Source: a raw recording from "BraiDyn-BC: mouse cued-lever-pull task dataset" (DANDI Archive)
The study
25 water-restricted, head-fixed mice were trained over 15 sessions to pull a lever with the right forelimb within 1 s of a tone and hold it for a water drop, during wide-field calcium imaging and behavioural recording. The collection was made to relate cortex-wide activity to movement and to behavioural change during learning.

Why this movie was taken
It is one of many recordings, not chosen for what it shows: awake female VG1-GC#73 (VGluT1-Cre::Ai162, 133 days old), training day 15 of 15. GCaMP6s in excitatory neurons reports population calcium, not single cells, through the intact skull. Olfactory bulbs top, visual cortex bottom, left hemisphere left. Left panel: blue-excited fluorescence, fixed contrast. Right panel: blue minus violet dF/F against each pixel's 25th percentile in the clip, black -4.5% to white +30.3%; some vessel signal remains. Nine raw frames are averaged per frame (about 0.3 s), 0 to 59.4 s, an excerpt of a longer session; brief events are blurred. No spatial scale. Tones (0.2 s): 3.9, 8.1, 28.1 s (pull too short, no water); 18.1, 41.2, 57.3 s (successful pull). Water: 18.6, 41.5, 57.5 s. Some pulls and licks occur without a tone, for example at 34.3 and 47.4 s.

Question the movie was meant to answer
Does activity across dorsal cortex change around tones, pulls, licks and water, and if so where and when?

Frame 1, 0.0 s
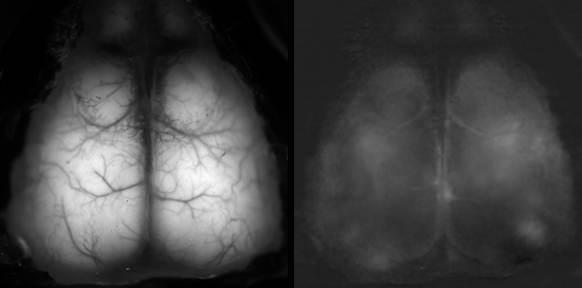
The dorsal cortex of an awake, trained mouse is seen through intact skull. Excitatory VGluT1 neurons carry GCaMP6s, so when they fire and calcium enters, fluorescence rises over tenths of a second and decays more slowly. Each point pools somata, dendrites and axons from many cells, probably weighted toward the upper layers. Both hemispheres express the sensor strongly; haemoglobin in surface veins and the midline sinus absorbs light, drawing dark branches across the raw image.

Frontal motor areas lie anteriorly, somatosensory cortex behind and lateral, retrosplenial cortex along the posterior midline and visual cortex at the back. Lever pulling with the right forelimb should engage left sensorimotor cortex, but in other mouse studies movement, licking and arousal also recruit much of the dorsal cortex on both sides. The tones, pulls and water will test which pattern appears here.

Now, 3.9 s before the first tone, the cortex is modestly and unevenly active, not silent. Calcium is raised in roughly matching central to anterolateral patches, probably limb somatosensory cortex (about 9 to 12% at the anterolateral end), and in a compact posterolateral focus on the right, probably in or near visual cortex. The lever sensor registers a tone-free pull as the clip starts, so part of this may be forelimb movement or its feedback; the rest could be spontaneous. The brighter midline and thin branching lines follow vessels, so they cannot be read as purely neuronal.

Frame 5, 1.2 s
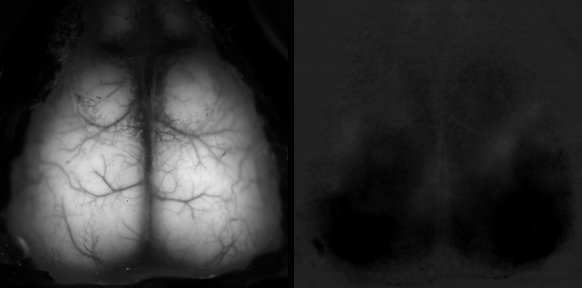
The cortex goes from patchy activity to a quieter state without any task cue, in the second after the tone-free pull at the start of the clip. The paired lateral patches, probably somatosensory, hold their level for about 0.3 s while frontal cortex already falls, and the right posterolateral focus briefly strengthens. All then fade over the next 0.9 s, leaving only a faint oblique strip in right lateral cortex. A decline this fast fits excitatory neurons reducing their firing while calcium is cleared and GCaMP6s unbinds it.

Posterior cortex falls furthest: by 1.2 s, visual and adjoining areas on both sides have dropped below their 25th-percentile reference, to the display floor in places, while frontal cortex stays near reference. This does not show that neurons are silent, only that calcium is low compared with the rest of the clip. The body-movement sensor is low over these 2 s (0.2 of its session average), so the bilateral lull fits stillness after the pull, though a shared spontaneous fluctuation would look the same. Incompletely corrected blood-volume changes could deepen the dip.

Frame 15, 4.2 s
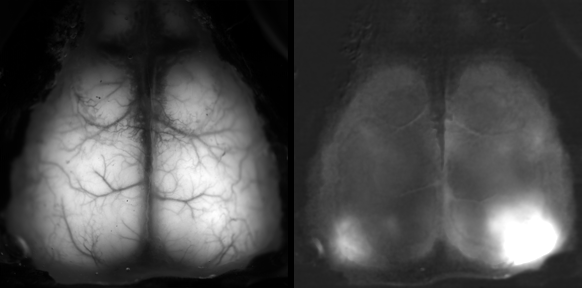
Around the first tone, at 3.9 s, excitatory neurons in right posterolateral cortex, probably visual cortex, become strongly active. Their calcium exceeds the display ceiling (about 30%) by 4.2 s, and a smaller focus, about 20%, appears at the matching site on the left. The rest of dorsal cortex rises only modestly on both sides, with no clear left forelimb-area focus although the lever sensor registers a pull from 4.0 s.

Before this, the lull gave way at 1.5 to 1.8 s to paired frontal and far-lateral patches, probably the barrel fields, while central somatosensory cortex and the olfactory bulbs stayed at or below reference. Activity then broadened, favouring the right by 2.7 s, and most of the cortex fell again by 3.3 s. With little body movement recorded, these look like spontaneous shared fluctuations. The right posterior focus was already rising at 3.6 s, so the tone may have boosted an ongoing event rather than started it.

The asymmetry might reflect visual input from the left field, with arousal or movement adding the broad rise; auditory cortex lies further lateral. Sideways tissue motion is far too small here to explain so large a focus.

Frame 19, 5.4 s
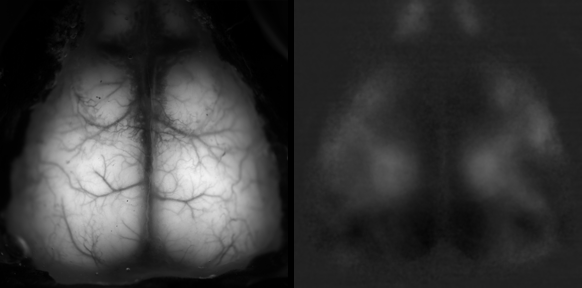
Activity shifts from posterior cortex to paired central patches, probably trunk and hindlimb somatosensory cortex. The right posterolateral focus falls below the display ceiling by 4.5 s but is still near 24%, then drops to 15% by 4.8 s and 9% by 5.1 s, a fall that GCaMP6s decay after one brief burst could produce. An abnormal synchronous discharge, as reported in some other GCaMP lines, is possible but a poor match: those events are nearly always bilaterally symmetric and largest in anterolateral cortex (PMC5604087), whereas this one is posterior and lopsided.

The central patches are rising at 4.2 s, peak at 4.8 s (16% left, 18% right) and have lost more than half of that by 5.4 s, with weaker activity extending anterolaterally and a separate far-lateral patch clearer on the right. They coincide with the recorded pull (4.0 to 4.7 s), lick contacts (4.3 to 4.5 s) and a rise in body movement. Their near symmetry, and the stronger anterolateral extension on the right, point to bilateral body and orofacial movement more than to right-forelimb control alone. Because no water came, reward cannot explain them.

Most of the cortex then quietens, medial posterior areas dropping below reference, while the olfactory bulbs stay slightly raised, possibly with sniffing.

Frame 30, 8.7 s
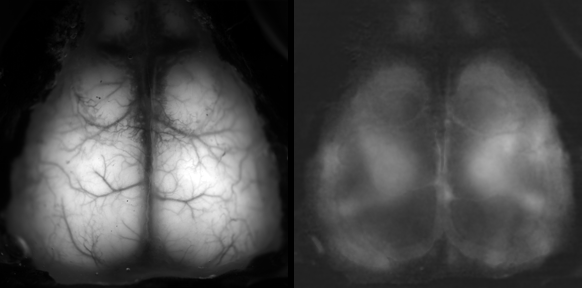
Around the second tone, at 8.1 s, excitatory neurons across most of dorsal cortex become active together. The paired central patches, probably trunk and limb somatosensory cortex, lead on the right and stay stronger there at 8.7 s (about 18% against 13%), ipsilateral to the pulling limb. Activity also rises in lateral and frontal cortex and in strips bordering visual cortex, while central visual cortex rises less.

The right posterolateral focus of the first tone does not return at this scale, so it was probably not a fixed tone response. The lever sensor registers the short pull at 8.3 to 8.8 s and licks at 8.5 to 8.7 s, and no water comes, so bilateral movement, sensory feedback or arousal fits the repeated central patches. The right patch was already raised at 7.2 to 7.8 s and higher still in the 0.3 s that starts with the tone, before the pull is detected, so preparation, sub-threshold movement or spontaneous activity may contribute.

Earlier, the cortex fell below reference at 6.0 s, then weak activity ran along medial frontal and retrosplenial cortex at 6.6 s before shifting laterally, suggesting alternating spontaneous networks. The bright midline vessels at 8.7 s are probably a blood signal that accompanies movement.

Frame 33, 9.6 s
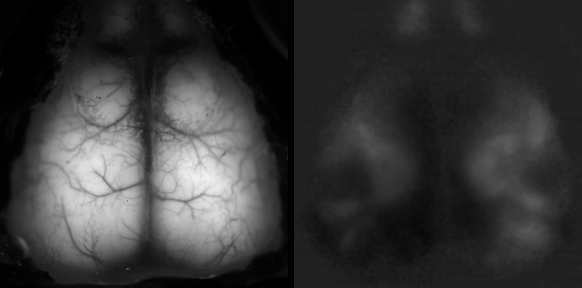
The cortex-wide response shrinks back to somatosensory cortex and then subsides, again with no water delivered. The paired central patches peak between 8.7 and 9.0 s and their anterolateral ends at 9.0 s, clearly stronger on the right (about 22% against 14%), while medial frontal, retrosplenial and visual areas are already falling. The lever is released at 8.8 s and lick contacts end at 8.7 s; the patches fade steadily through 9.6 s, and the medial and posterior areas end below reference. As after the first tone, the somatosensory patches outlast the rest, which fits lingering sensory feedback from body movement, although slow GCaMP6s decay also prolongs the strongest signals.

The remaining activity curves around a dimmer lateral oval on both sides, perhaps the whisker barrel field, suggesting trunk and limb territories were more engaged than whiskers. By 9.6 s a separate right posterolateral patch emerges, with a faint left partner, near the first-tone focus but much weaker; its late arrival argues against a direct tone response. The olfactory bulbs stay raised while cortex falls, so their drive is later or partly independent.

The midline vessel signal more than halves within 0.3 s, so it is brief, but its cause, blood or slight out-of-plane movement, cannot be told.

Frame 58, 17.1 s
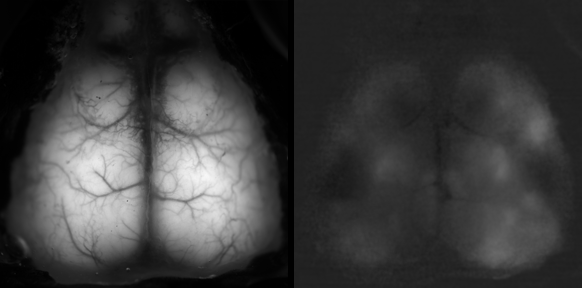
With no tone or water for over 7 s, excitatory neurons pass through several distinct, mostly bilateral patterns. After posterior cortex falls below reference at 10.8 s, the paired central somatosensory patches return at 11.4 to 11.7 s (about 13%), with raised posterolateral cortex, and are waning by 12.0 s. A tone-free pull is registered at 11.1 s, so a movement alone suffices for the task pattern.

By 12.9 to 13.8 s the pattern has reversed: the lateral ovals that were dim at 9.6 s are active together with paired frontal areas and posterior cortex, while the central territories and olfactory bulbs drop below reference. This strengthens the barrel-field reading, since barrel cortex densely innervates frontal whisker motor cortex (PMC5196025), and whisking is a plausible cause. Yet body movement over 12 to 14 s is the lowest of the clip so far, so this would be whisking in a still animal, or an internally generated state.

Midline and retrosplenial cortex join at 14.1 s, and by 14.4 s, just after another tone-free pull at 14.2 s, frontal and barrel areas peak at 11 to 14% with only modest central activity. Activity is broad and weak at 14.7 s, strongest in left posterior cortex by 15.0 s, and most lateral and frontal cortex dips by 15.9 s. At 17.1 s, 1 s before the next tone, it has risen again, favouring right visual and anterolateral cortex. The coming response will therefore start from an already active, asymmetric cortex.

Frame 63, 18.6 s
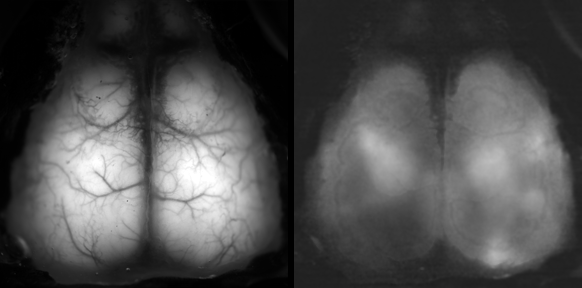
On this first successful trial, the tone and pull are accompanied by cortex-wide excitation, plus a left-sided strip that fits right-forelimb control. Within about 0.3 s of the tone at 18.1 s, calcium rises across frontal, lateral and midline cortex in both hemispheres. By 18.6 s the left central patch extends as a bright anterolateral strip, probably into forelimb somatosensory and adjoining motor cortex, while its right partner is at least as active but rounder, and right anterolateral, perhaps orofacial, cortex is strong too. Reaching and limb feedback could both drive the strip. It was already rising at 18.3 s, before water and before the lever sensor registers the pull or the first lick at 18.6 s, so reward did not start it; the tone, preparation or the first movement before detection could have.

Left visual cortex stays comparatively low, whereas a focus at the right posterior edge brightens, so the broad rise is not uniform. Fine vessel contours suggest that some blood signal adds to it.

Before the tone, posterolateral activity on both sides peaked at 17.4 s, then the central patches, mainly the right, at 17.7 s. The cortex was quietening by 18.0 s, making a fresh tone- or movement-related recruitment more likely than simple continuation.

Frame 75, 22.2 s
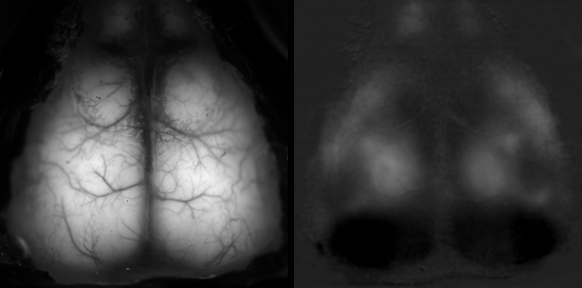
After water arrives at 18.6 s, excitatory neurons in somatosensory cortex stay strongly active for about 3 s, far longer than after the two unrewarded pulls, while the rest of the cortex withdraws. The left central patch and its anterolateral strip peak near 19.8 s (about 29% against 23% on the right in the central patches), then fall steeply after 21.6 s to a rounder, more nearly symmetrical pair by 22.2 s. The duration outlasts GCaMP6s decay from one brief burst, so something sustains the firing. Lick contacts run from 18.6 to 21.4 s and body movement is high from 18 to 22 s, and the fall follows their end. The lever sensor, by contrast, still reads pulled at 22.2 s, so holding the lever does not by itself keep these neurons active; the left bias may reflect active right-forelimb effort or feedback. Reward-related arousal could add to this.

Far-lateral patches beside the still-dim barrel ovals persist until about 21.9 s, and paired anterolateral strips stand out at 22.2 s, perhaps orofacial cortex. Visual cortex, the left first, sinks progressively to the display floor, suggesting suppression or disengagement, although uncorrected blood volume could deepen it. The olfactory bulbs rise to a peak near 20.4 s and then ebb, possibly with sniffing. The midline flash at 18.9 to 19.2 s follows the sinus and is too large for sideways motion, so probably reflects less blood in it or slight out-of-plane movement.

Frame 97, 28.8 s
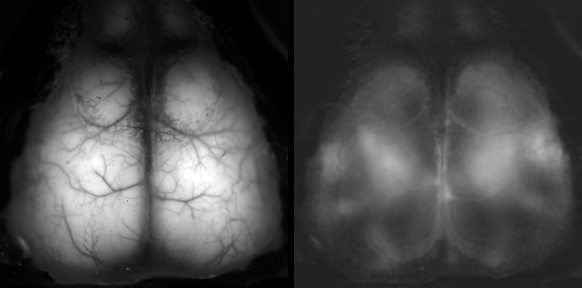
Around the third tone, at 28.1 s, excitatory neurons in bilateral sensorimotor cortex are recruited twice, once before the tone and once after it. The paired central patches, probably trunk and limb cortex, reach about 16% and are nearly symmetrical at 27.6 s, with raised posterolateral cortex and olfactory bulbs. No pull or lick is registered then, so postural movement, sniffing or spontaneous activity is likelier than lever use. They fall to about 8% by 28.2 s, then rise again to 18% at 28.8 s, so the second rise is a fresh recruitment after the tone.

It coincides with the short pull (28.3 to 29.0 s) and licks (28.6 to 28.8 s). The left patch again extends anterolaterally as on the rewarded trial; since this pull earned no water, the strip better fits forelimb movement and feedback than reward. However, the right extension is just as strong and far-lateral patches brighten on both sides, so recruitment is not purely contralateral. Posterolateral cortex has dimmed, and the bright midline again follows vessels.

Earlier, the post-reward pattern had collapsed by 22.8 s although the lever stayed pulled until 24.2 s. At 23.4 s right lateral and visual cortex was low while left visual cortex recovered. Weak activity then became broad, favoured right lateral cortex at 25.5 s, and shifted to posterolateral areas on both sides by 26.7 s, consistent with changing spontaneous networks.

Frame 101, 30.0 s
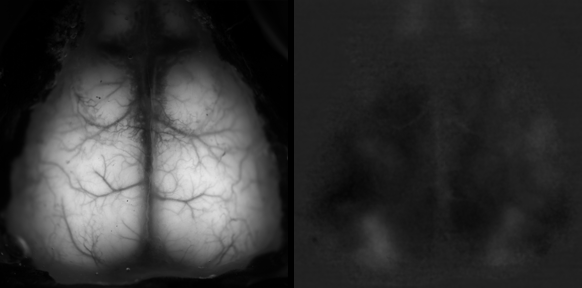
With no water delivered, the sensorimotor response ends within 2 s of the tone, whereas after the rewarded pull it lasted about 3 s beyond water delivery. Lick contacts stop at 28.8 s and the lever is released at 29.0 s, so this supports the idea that licking, continued movement or reward-related arousal prolonged that response, though one rewarded trial is little evidence. The paired central patches peak at 28.8 to 29.1 s, then lose most of their calcium by 29.7 s, suggesting that excitatory firing dropped sharply rather than tapered. Medial posterior cortex, probably retrosplenial and medial visual, falls first and the somatosensory patches later, as on the earlier unrewarded trials.

As they fade, paired posterolateral patches, probably in visual cortex, strengthen at 29.7 s and persist at 30.0 s, stronger on the left. A similar late patch at 9.6 s favoured the right, so this may be a recurring post-movement state with variable laterality, but such patches also occur spontaneously. Left lateral cortex, including the probable barrel field, meanwhile drops below reference while its right counterpart stays near it. The olfactory bulbs weaken too, perhaps as sniffing subsides.

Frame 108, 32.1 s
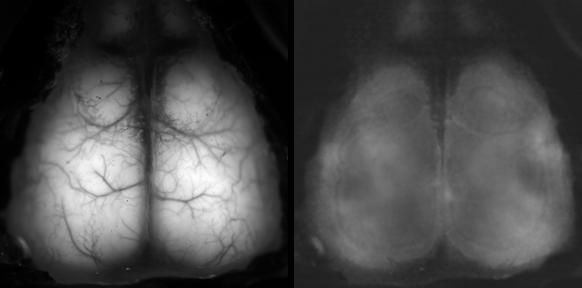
Activity passes from a midline and posterior network to most of dorsal cortex, the change coinciding with a tone-free pull. At 30.3 s, lateral, frontal and central somatosensory cortex on both sides falls toward the display floor while the posterolateral patches persist. Excitatory neurons then become active along medial frontal and retrosplenial cortex at 30.6 s, strongly by 30.9 s (retrosplenial cortex about 15%), joined by visual cortex, while the central somatosensory territories stay low. This resembles the weaker midline pattern at 6.6 s and recalls the default-mode-like coupling described in awake rats (PMC3220684). Body movement from 30 to 32 s is low (0.2), so it fits a quiet animal.

The medial frontal part fades by 31.5 s, leaving visual cortex, stronger on the right. By 32.1 s, within 0.3 s, calcium rises nearly everywhere, including the somatosensory areas, while the probable barrel ovals remain dimmer. The lever sensor registers a pull from 31.9 s and a lick at 32.1 s, with no tone or water, so movement or its feedback is the likeliest trigger. The olfactory bulbs rise too, and sharp vessel edges suggest some blood signal. Broad recruitment therefore needs no tone, which weakens tone-specific readings of the earlier surges.

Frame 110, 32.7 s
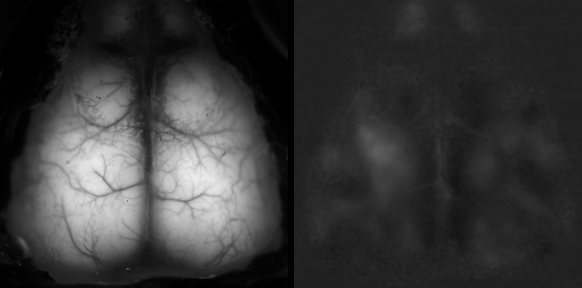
The cortex-wide surge collapses within 0.6 s, leaving left somatosensory cortex as the main active area while the right forelimb is still pulling. At 32.4 s, excitatory neurons in the left central patch and its anterolateral strip stand out more clearly (strip about 12% against 9% on the right) while frontal and posterior areas are already falling. By 32.7 s the strip is dimmer but still dominant, 6% against 2%, and medial posterior cortex, probably retrosplenial, is near or below reference.

The lever sensor reads pulled from 31.9 to 32.8 s, with one lick at 32.1 s and no tone or water. This left-biased remnant is therefore the clearest sign so far of contralateral forelimb control or feedback: it outlasts the bilateral surge and the lick and needs neither hearing nor reward. It is one event, so a chance spontaneous asymmetry cannot be excluded. The olfactory bulbs peak at 32.4 s, just after cortex, and stay raised as it quietens, perhaps with sniffing.

So fast a global fall is quick for GCaMP6s, so residual blood signal may have inflated the 32.1 s peak.

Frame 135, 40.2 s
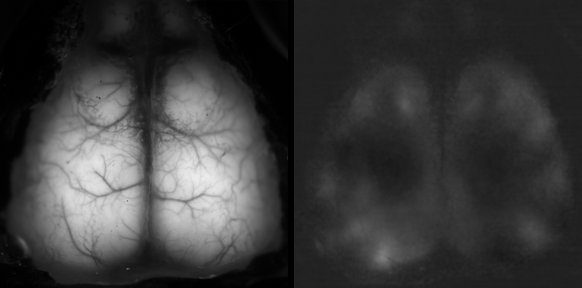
Without a tone or water, the cortex cycles through opposing bilateral networks, interrupted by a brief response to a pull. At 33.9 s, excitatory neurons in paired medial frontal cortex and the probable barrel fields are active together, while central somatosensory cortex, anterolateral (perhaps orofacial) cortex and the olfactory bulbs are below reference. This repeats the 13.2 s pattern, strengthening a whisker sensory-motor interpretation. It precedes the untoned pull at 34.3 s, so preparation is possible, but the earlier recurrence argues against a pull-specific signal.

At 34.5 to 34.8 s, with the pull and lick contacts (34.4 to 34.6 s), the central patches rise to 8 or 9% on both sides and their anterolateral ends to 8% left and 12% right, alongside broad activity. By 35.1 s this is fading and visual and medial posterior cortex dominate. Central cortex then stays near or below reference through 36.3 s although the lever reads pulled until 37.2 s, so a held lever alone does not sustain it. A weaker frontal-barrel pattern, left-biased, returns at 36.6 to 37.2 s with the bulbs low again; at 39.0 s the bulbs are raised and left barrel cortex slightly low. Breathing linked to whisking could explain this opposition.

Central and right anterolateral activity at 37.8 s then gives way to posterolateral patches. By 40.2 s, 1 s before the next tone, frontal and posterolateral cortex are modestly active around low somatosensory cores.

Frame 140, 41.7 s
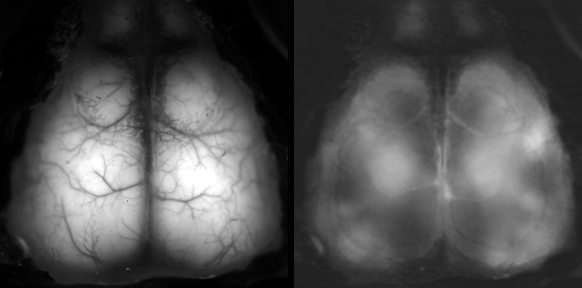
On the second rewarded trial, excitatory neurons across both hemispheres become active within about 0.5 s of the tone at 41.2 s, from a low, right-biased starting state. After a dip at 40.5 s, deepest in right visual cortex, right anterolateral and posterolateral cortex are already raised at 41.1 s while much of the left stays low. By 41.4 s, as the pull is registered, calcium rises broadly, and by 41.7 s the paired central somatosensory patches are strong at about 20%, around dimmer probable barrel ovals.

The strongest focus, however, is right anterolateral, perhaps orofacial cortex, ipsilateral to the pulling limb. Lick contacts begin at 41.6 s, so licking or jaw movement could add to it, but it was already up at 41.1 s, before tone, pull or water. It has outshone its left partner in nearly every surge so far, so the asymmetry may partly reflect this animal or the viewing angle. The left forelimb strip is weaker here than its right partner (15% against 19%), so right-forelimb control alone does not explain the pattern. Because the rise was under way around water delivery at 41.5 s, pull and arousal probably contribute alongside any reward response. The olfactory bulbs, faintly raised since 40.8 s, may reflect anticipatory sniffing; bright midline vessels again suggest a movement-linked blood signal.

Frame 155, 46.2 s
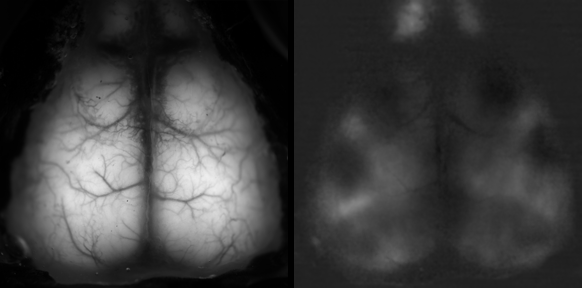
The second reward is again followed by about 3 s of strong somatosensory activity, so prolonged engagement after water now has two examples, against short responses after the unrewarded pulls. Excitatory neurons in the paired central patches, probably trunk and limb cortex, reach about 25% by 42.0 s, reach or exceed the display ceiling in places at 43.2 to 43.8 s and stay strong to 45.0 s. Licks end at 43.9 s and the lever is released at 44.3 s, yet the patches outlast both while body movement remains high, so continuing postural movement is the better candidate for their persistence. The left bias even grows after release (30% against 23% at 45.0 s), so holding the lever cannot explain it. The right anterolateral focus has roughly halved by 42.6 s.

Visual cortex stays low during the peak, then rebounds from 44.7 s to about 15% on both sides at 45.3 s, as high as in any bilateral event of the clip so far. A narrow strip behind each barrel oval, brightest on the left (about 24%), peaks near 45.0 s as well. Activity thus moves backward as the central patches collapse, perhaps as movement ends. By 46.2 s most cortex is near reference and right frontal cortex below it, while the left strip lingers. The olfactory bulbs peak at 45.9 s as cortex falls, perhaps with sniffing.

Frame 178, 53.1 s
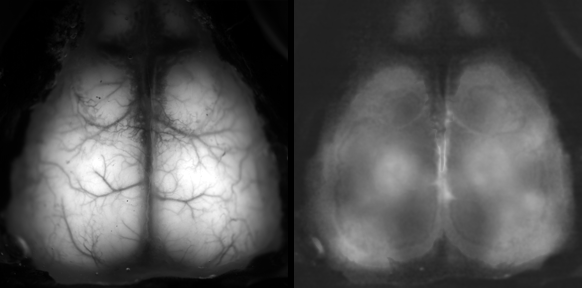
Tone-free pulls are followed by the same sensorimotor pattern seen in the task, so neither tone nor water is needed for it. Excitatory activity is near reference across most cortex at 47.4 s, when a pull (to 48.2 s) and licks (to 48.0 s) begin. The paired central patches (probably trunk and limb cortex) and their anterolateral extensions rise by 47.7 s and peak at 48.0 to 48.3 s at about 15 to 17% centrally, around dim probable barrel ovals and low visual cortex, and are already falling at 48.6 s. The extension is stronger on the right (20% against 14%), which fits licking or bilateral body movement better than right-forelimb control alone.

By 49.8 s the central patches have faded, leaving lateral remnants. At 50.7 s somatosensory cortex nears the display floor while paired posterolateral foci, probably in visual cortex, stay active, another example of the late posterior state. A brief tone-free pull at 51.2 s brings only a weak central response, stronger on the left, at 51.3 to 51.6 s. Posterior cortex, mainly the left, stands out from 51.9 s and strengthens to 52.8 s.

By 53.1 s, more than 4 s before the next tone, calcium is raised cortex-wide with the central patches prominent. Another tone-free pull (53.1 to 53.3 s) and a lick coincide with this, so movement is the likely driver; bright sinus and vessel edges suggest blood signal inflates the rise.

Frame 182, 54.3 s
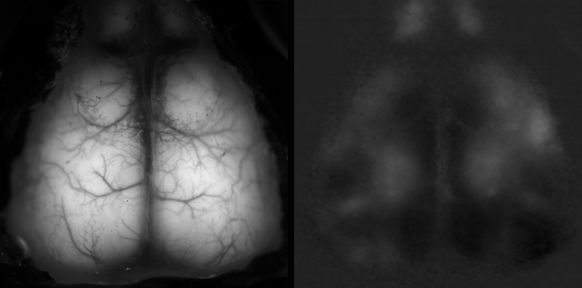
The cortex-wide surge around a tone-free pull peaks and collapses within about a second, much like the one at 32.1 s, which also came with a pull. The lever is registered from 53.1 to 53.3 s and a lick at 53.2 s, with no tone or water. Calcium rises further in both hemispheres at 53.4 s. Excitatory neurons in the paired central patches, probably trunk and limb cortex, then stay strong through 53.7 s (about 20%) as frontal and medial areas start to fall. The right patch spreads anterolaterally at least as far as the left, favouring bilateral body or facial movement over right-forelimb control alone.

By 54.3 s the central patches are weak and right visual cortex is below reference. The most persistent cortical focus is right anterolateral, perhaps orofacial cortex, near the one seen around the second reward. Its return with a single lick contact and no water shows that it needs neither tone nor reward, and fits licking or jaw movement. The olfactory bulbs also stay raised, possibly with sniffing.

The midline vessel signal peaks at 53.4 s and is largely gone by 54.0 s, so a movement-linked blood signal may exaggerate both the surge and its fall.

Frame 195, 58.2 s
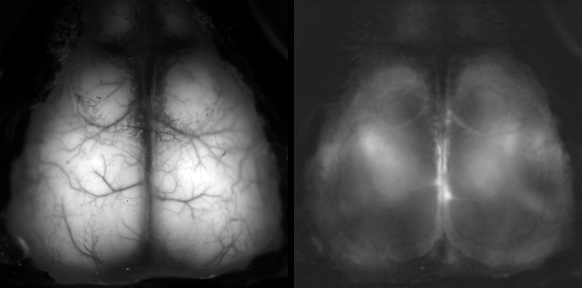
The third rewarded trial recruits excitatory neurons across both hemispheres from a quiet starting state, so this onset is cleaner than most earlier ones. At 57.0 s, just before the tone at 57.3 s, most cortex is near or below reference, with only weak posterior activity. By 57.6 s calcium has risen broadly and fairly evenly, and by 58.2 s activity concentrates in the central somatosensory patches and their anterolateral extensions. The left strip is brightest at its anterolateral end (about 20%), fitting right-forelimb pulling and feedback; the slightly weaker right extension suggests bilateral movement or licking too. The pull is registered from 57.4 s, water comes at 57.5 s and licks from 57.7 s, so tone, pull and reward cannot be separated. The bright sinus follows movement here as before, so some blood signal may add to the rise.

Beforehand, the late posterior state recurred: a left posterolateral focus at 54.6 to 54.9 s became bilateral by 55.5 s, joined by frontal and probable barrel areas. By 56.4 s medial frontal and retrosplenial cortex and the left barrel field were active while other lateral cortex neared the floor. Body movement is low throughout (0.3 to 0.4 of its session average), consistent with spontaneous network switching in a still animal.

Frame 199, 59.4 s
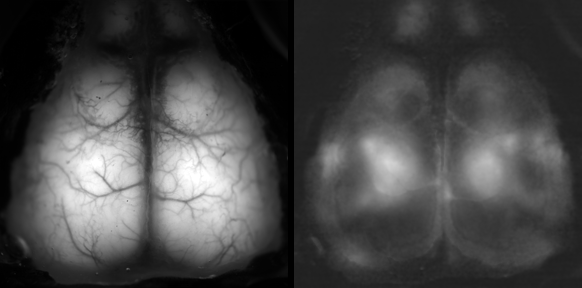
After the third reward, excitatory neurons in somatosensory cortex become steadily more active while central visual cortex stays low, as during the sustained phase after the earlier rewards. The left strip is brightest at its anterolateral end at 58.2 s. By 59.4 s that end has weakened from 20 to 16% while the central patch, probably trunk and hindlimb cortex, has climbed to 22%, and the right partner has rounded up too. This suggests a shift from forelimb pulling toward postural feedback, although the lever still reads pulled; persistent far-lateral patches beside dim barrel ovals may reflect the licking recorded from 57.7 to 59.3 s. Posterior-edge foci rise until about 58.8 s and then weaken. The olfactory bulbs climb, possibly with sniffing.

The midline vessel signal falls by more than half between 58.2 and 59.1 s while the patches keep growing, so that signal does not explain them. Activity is still high 1.9 s after water, when the clip ends, so this trial supports a sustained post-reward phase but cannot show its full duration. Across the clip, central-patch calcium averaged over 2 s follows the body-movement sensor closely (correlation about 0.94, still about 0.85 without the rewarded bouts), whereas visual cortex follows it weakly (0.3 to 0.4). Sensorimotor recruitment is strongest and longest after reward because, most simply, the mouse then moves and licks longest.

